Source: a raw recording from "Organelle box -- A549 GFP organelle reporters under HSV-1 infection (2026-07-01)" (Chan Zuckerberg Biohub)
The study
Live A549 human lung adenocarcinoma cells, each well carrying one GFP-tagged organelle marker, were left uninfected or given mCherry-tagged herpes simplex virus 1 (HSV-1) at MOI 3 and imaged on a spinning-disk confocal every 3 h.

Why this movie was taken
It is one of 16 fields from infected well B4, in a collection recording organelle markers with and without virus; 9 uninfected fields come from well A4. Nobody chose it for what it shows. Four panels of one field: top left, GFP-tagged ACTB (actin cytoskeleton marker), maximum projection that may not span the whole cell depth; top right, label-free phase reconstructed from brightfield, one plane; bottom left, the virus's mCherry, which fills infected cells, one plane; bottom right, Hoechst (DNA), one plane. Seven frames at 0, 3, 6, 9, 12, 15 and 18 h after virus was added; 0.351 µm per pixel. Fluorescence is reduced in size, shown at gamma 0.7 with fixed contrast, and the brightest parts can saturate. Bleaching, drift and focus are uncorrected. Cells can move, divide or detach unseen between frames. Fields of one well may overlap and are not independent replicates.

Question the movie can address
Do the actin reporter, cell shape, viral mCherry and nuclei change over 18 h after virus is added, and if so when and in which cells?

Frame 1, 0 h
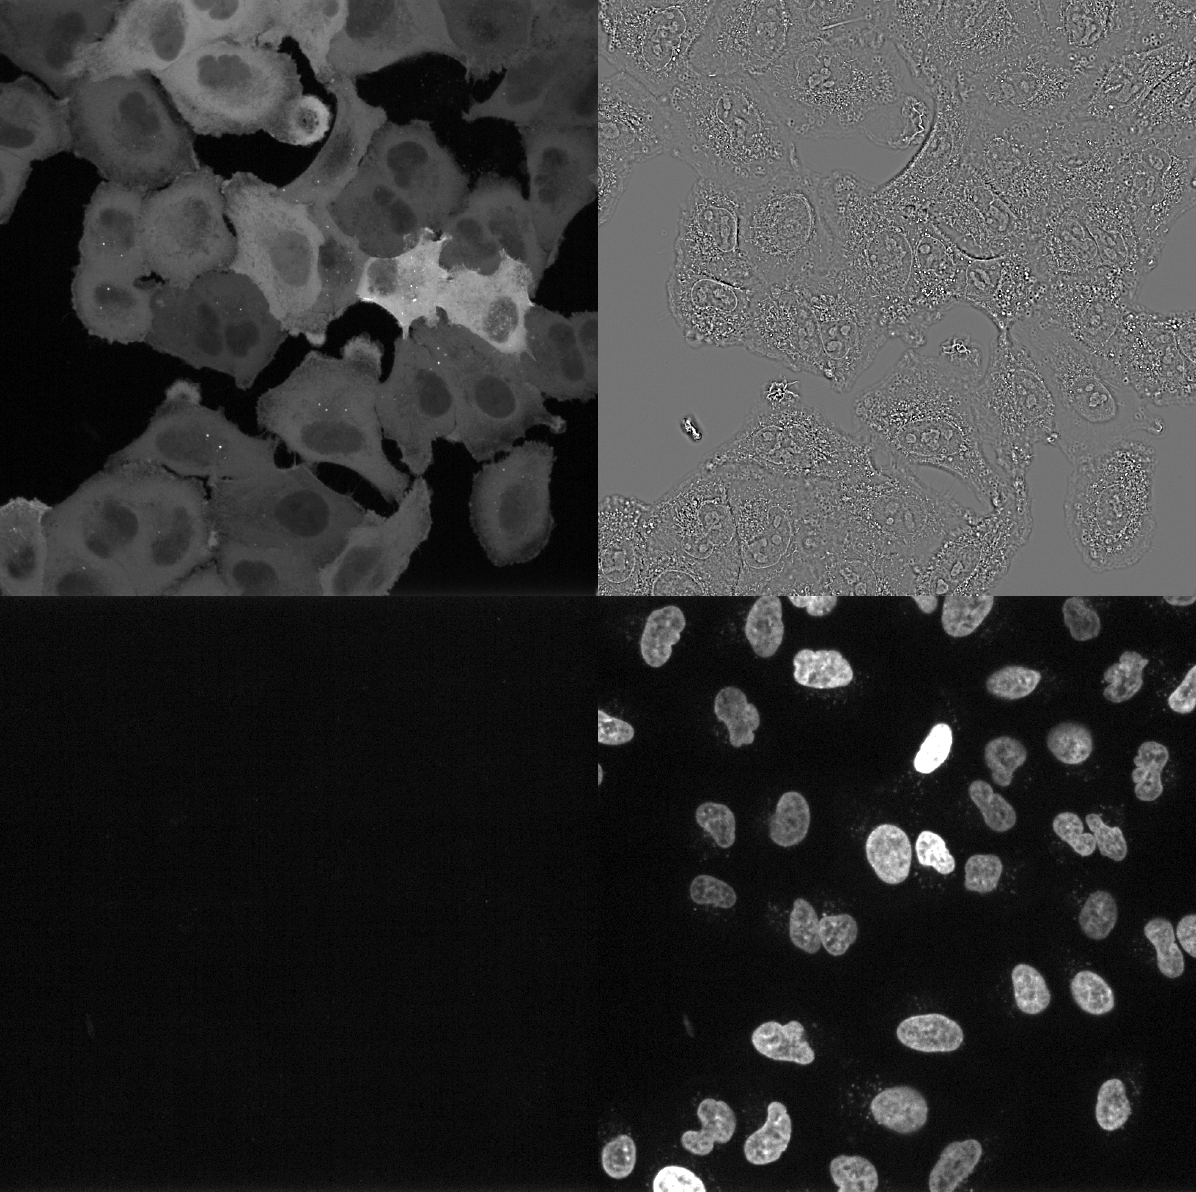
These A549 cells are lung-derived epithelial cancer cells that adhere, spread and join into islands. Their shape depends on actin cycling between soluble monomers and filaments that support the cortex, the protrusions and the attachments to neighbours and substrate. HSV-1 is known to deliver its DNA to the nucleus, where immediate-early, early and late genes are expressed in sequence. In many cell types, infected nuclei then build replication compartments that push host chromatin aside, and the cells retract and round. The experiment asks whether that happens here and in which cells. At MOI 3, random delivery would leave only about 5% of cells without an infectious particle, though the effective dose may differ.

At 0 h the cells show no sign of viral gene expression: mCherry is at background, as expected before the virus has had time to make protein. Most cells are flat and spread, with clear nucleoli in phase. ACTB-GFP is mostly diffuse through the cytoplasm and weaker over nuclei, probably because much of it is monomer, with modest enrichment at ruffled or spiky free edges and few obvious stress fibres. Two adjoining cells carry far more reporter, so each cell needs its own baseline. Hoechst shows textured chromatin, and many nuclei are already lobed or indented, so irregular nuclear shape alone will not indicate infection.

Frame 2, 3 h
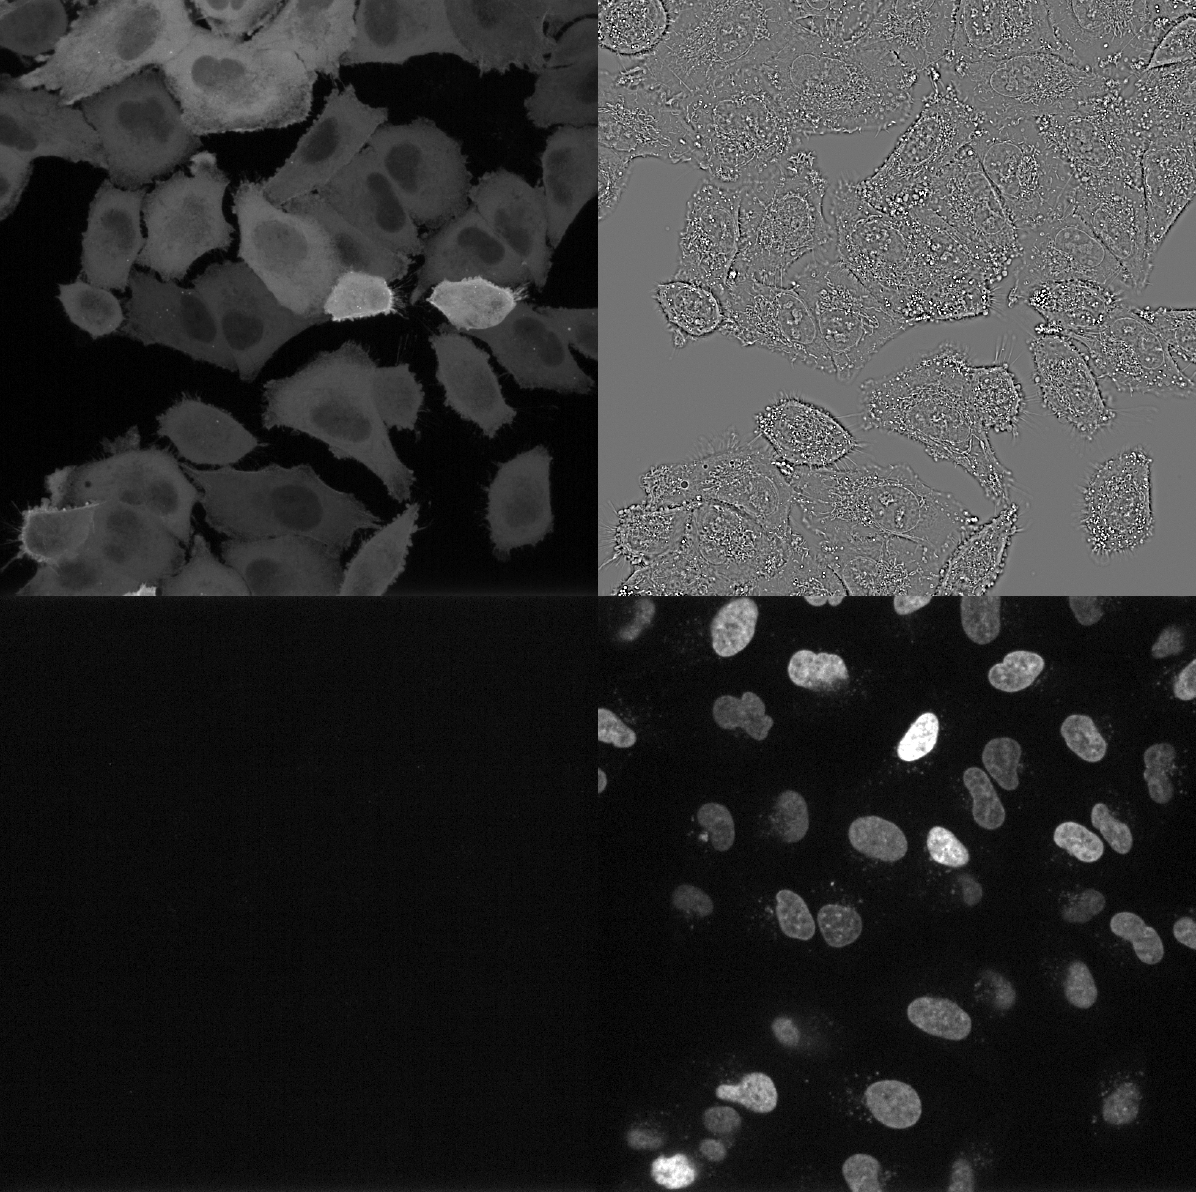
Many cells have pulled in their margins and partly lost contact with their neighbours, although mCherry remains at background; ACTB-GFP-positive cells cover about 69% of the field, down from 77%. The two high-reporter cells, joined at 0 h, are now separate and compact, with spiky edges. Several cells in the lower half have also shrunk in footprint, widening the gaps between them. Fine ACTB-GFP-positive projections around them are probably retraction fibres, left where the membrane withdrew from persistent attachments, though some could be filopodia. This suggests that cortical tension is outcompeting adhesion. Other cells stay broadly spread, so the response is uneven.

Three uninfected fields in another well instead spread further over the same 3 h, so imaging or incubation stress common to both wells is an unlikely cause. Early HSV-1 activity before mCherry is detectable could explain it, but something else in the inoculum, or a difference between wells, is not excluded. Brighter ACTB-GFP in compact cells probably reflects greater thickness rather than new actin. Several nuclei of contracted cells look dim and blurred, probably because they have risen out of the single Hoechst plane, so this is not evidence of chromatin loss or viral replication compartments.

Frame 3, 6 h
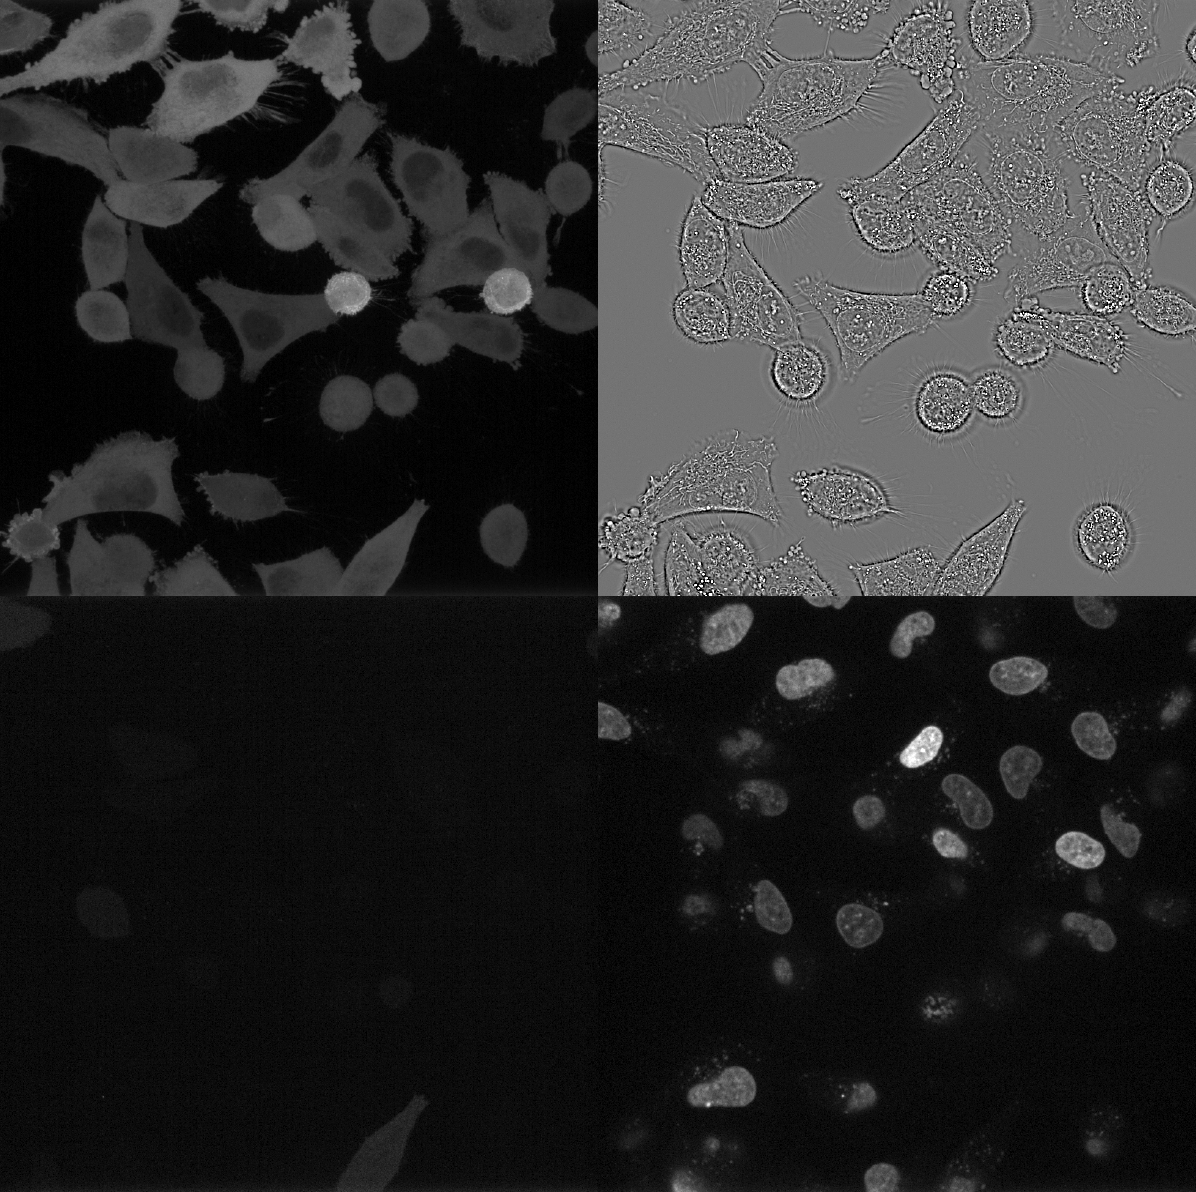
Viral gene expression has now become detectable in a few cells, while the retraction seen at 3 h has progressed to rounding in many, and cell cover has dropped to about 46% of the field. Faint mCherry appears in a still-elongated, attached cell near the lower edge, a compact cell on the left, one at the upper-left corner and, barely, a few others. Rounding and mCherry do not match cell for cell: both high-reporter cells are now spheres without evident mCherry. Uninfected fields keep spreading at this time (74–90% cover), so the rounding goes with the inoculated well. Early infection could alter adhesion before the reporter accumulates; an effect of other inoculum components remains possible.

A broadly spread cell in the centre has rounded beside its small neighbour, leaving fine radial fibres, probably membrane still tethered to old adhesions as cortical tension pulls the body in. ACTB-GFP stays largely diffuse, and nuclear shadows fade in round cells because more cytoplasm overlies them in projection. The central round cell's DNA is gathered into short, separate strands and clumps with no smooth nuclear outline, so this cell has probably entered mitosis, although it lies partly out of the Hoechst plane. So many cells rounding together makes mitosis alone unlikely for the field.

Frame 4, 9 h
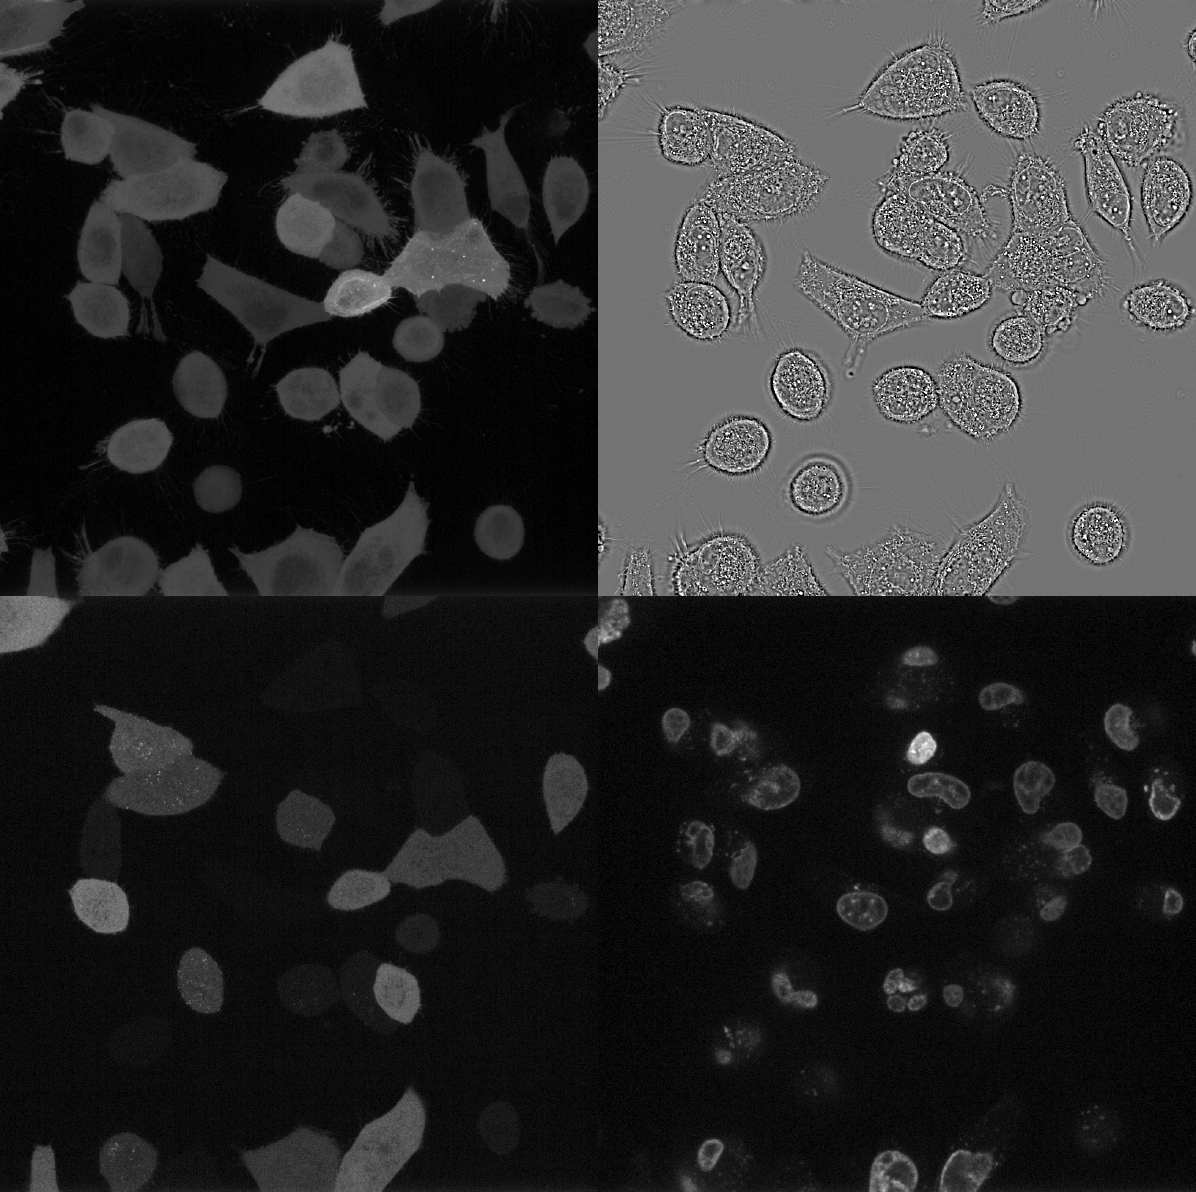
Viral gene expression has now spread through much of the population just as retraction deepens: cells cover only about 33% of the field, and roughly 70% of that area carries detectable mCherry. The elongated lower-edge cell and the compact left cell, both faint at 6 h, are much brighter, and many others have turned on to different degrees, probably reflecting differences in viral dose, entry time and cell state; even at MOI 5 the onset of HSV-1 reporter expression varied by more than 3 h between cells [PMC5671993]. Several mCherry-positive cells, including two broad ones at the lower edge, have rim-bright, hollow-looking Hoechst, which fits viral replication compartments pushing chromatin outward. A spread central cell lacking clear mCherry keeps a textured nucleus.

The upper islands have broken into compact or tapered cells with retraction fibres, yet rounding is neither obligatory nor permanent. The two high-reporter spheres have re-spread, one broadly with new ACTB-GFP puncta, and now express mCherry; their 6 h rounding was therefore not terminal. Some round cells remain dim, perhaps partly because they lie above the mCherry plane.

Where the central round cell held condensed DNA at 6 h, an intact cell now holds several small, separate nuclei. It probably left mitosis without segregating its chromosomes properly; nuclear fragmentation in apoptosis is the alternative.

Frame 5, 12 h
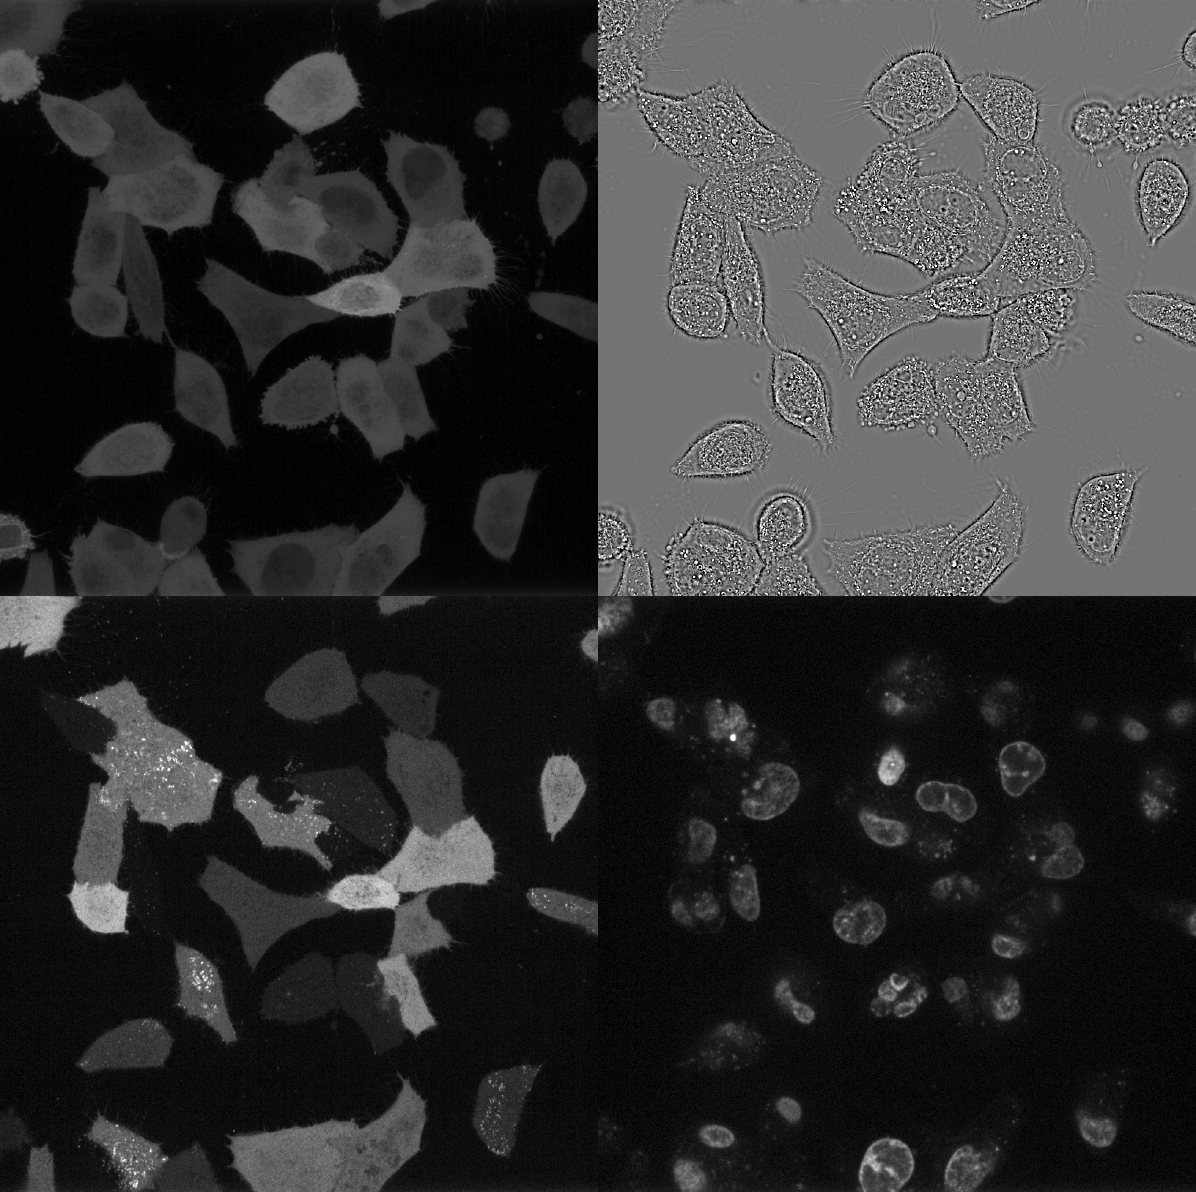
Viral gene expression keeps rising while some cells re-spread and rebuild contacts, so rounding was reversible in those cells, though the recovery is partial: cover is about 39% of the field, up from 33% at 9 h but half its starting 77%. Round cells in the lower field have mostly become flat or tapered, the upper-left cells have rejoined into islands, and ACTB-GFP again shows clear nuclear shadows as cells thin. This weakens the case for early retraction as lasting viral damage in the cells that recover; recovery from an inoculation effect or a transient infection response both remain possible.

The spread central cell now makes mCherry yet keeps a textured nucleus. A broad cell on the upper right, only faintly positive at 9 h, is now clearly positive and has a rim-bright nucleus. Chromatin bars cross its nucleus, a bean-shaped one in the central cluster and one at the lower edge, perhaps strands caught between expanding replication compartments. Several cells, including the upper-left pair, carry bright mCherry puncta, perhaps vesicles or viral assemblies. The pair's mCherry looks continuous, but their differing ACTB-GFP levels argue against full fusion.

The cluster of small separate nuclei persists in an attached, weakly mCherry-positive cell, favouring failed division over apoptosis. Near the upper-right edge, three cells have rounded, two of them blebbing strongly, each with one compact-looking nucleus and no evident mCherry, so rounding still begins in cells before their reporter appears.

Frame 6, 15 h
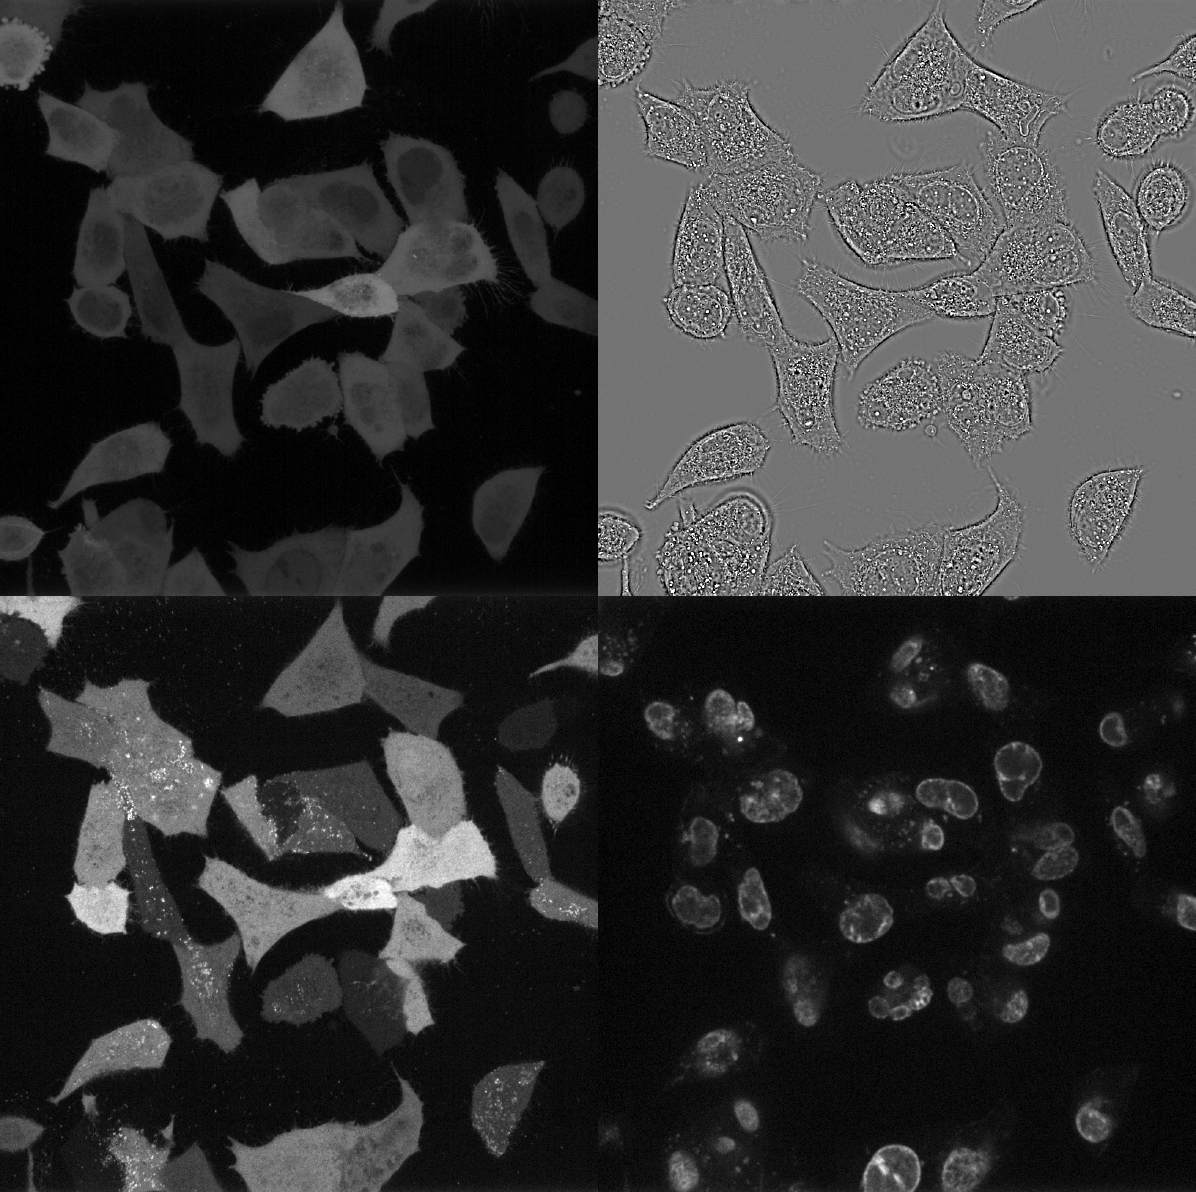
Viral gene expression is now nearly population-wide and still climbing, yet the cells stay attached and keep spreading slightly. The small upper-left cell and the elongated cell below it, both nearly dark at 12 h, now make clear mCherry, and the central spread cell and the two upper cells have brightened. The upper cell, compact at 12 h, is now flat and angular. Late starters could reflect delayed primary infection or spread from neighbours; timing alone cannot decide.

mCherry puncta now appear in more cells and cluster where the elongated cell meets the upper-left island. They could be vesicles or viral assemblies moving toward contacts; in epithelia HSV-1 can deliver progeny directly to cell junctions [PMC8704881]. The central cell's chromatin now looks more peripheral, suggesting developing replication compartments.

ACTB-GFP remains diffuse, without obvious collapse. Near the upper-right edge, a cell without detectable ACTB-GFP has flattened from its blebbing round form, begun to make faint mCherry and shows a rim-bright nucleus; it touches a still-round ACTB-GFP-positive cell that makes almost none. Infection is therefore advancing there in a cell that survived rounding.

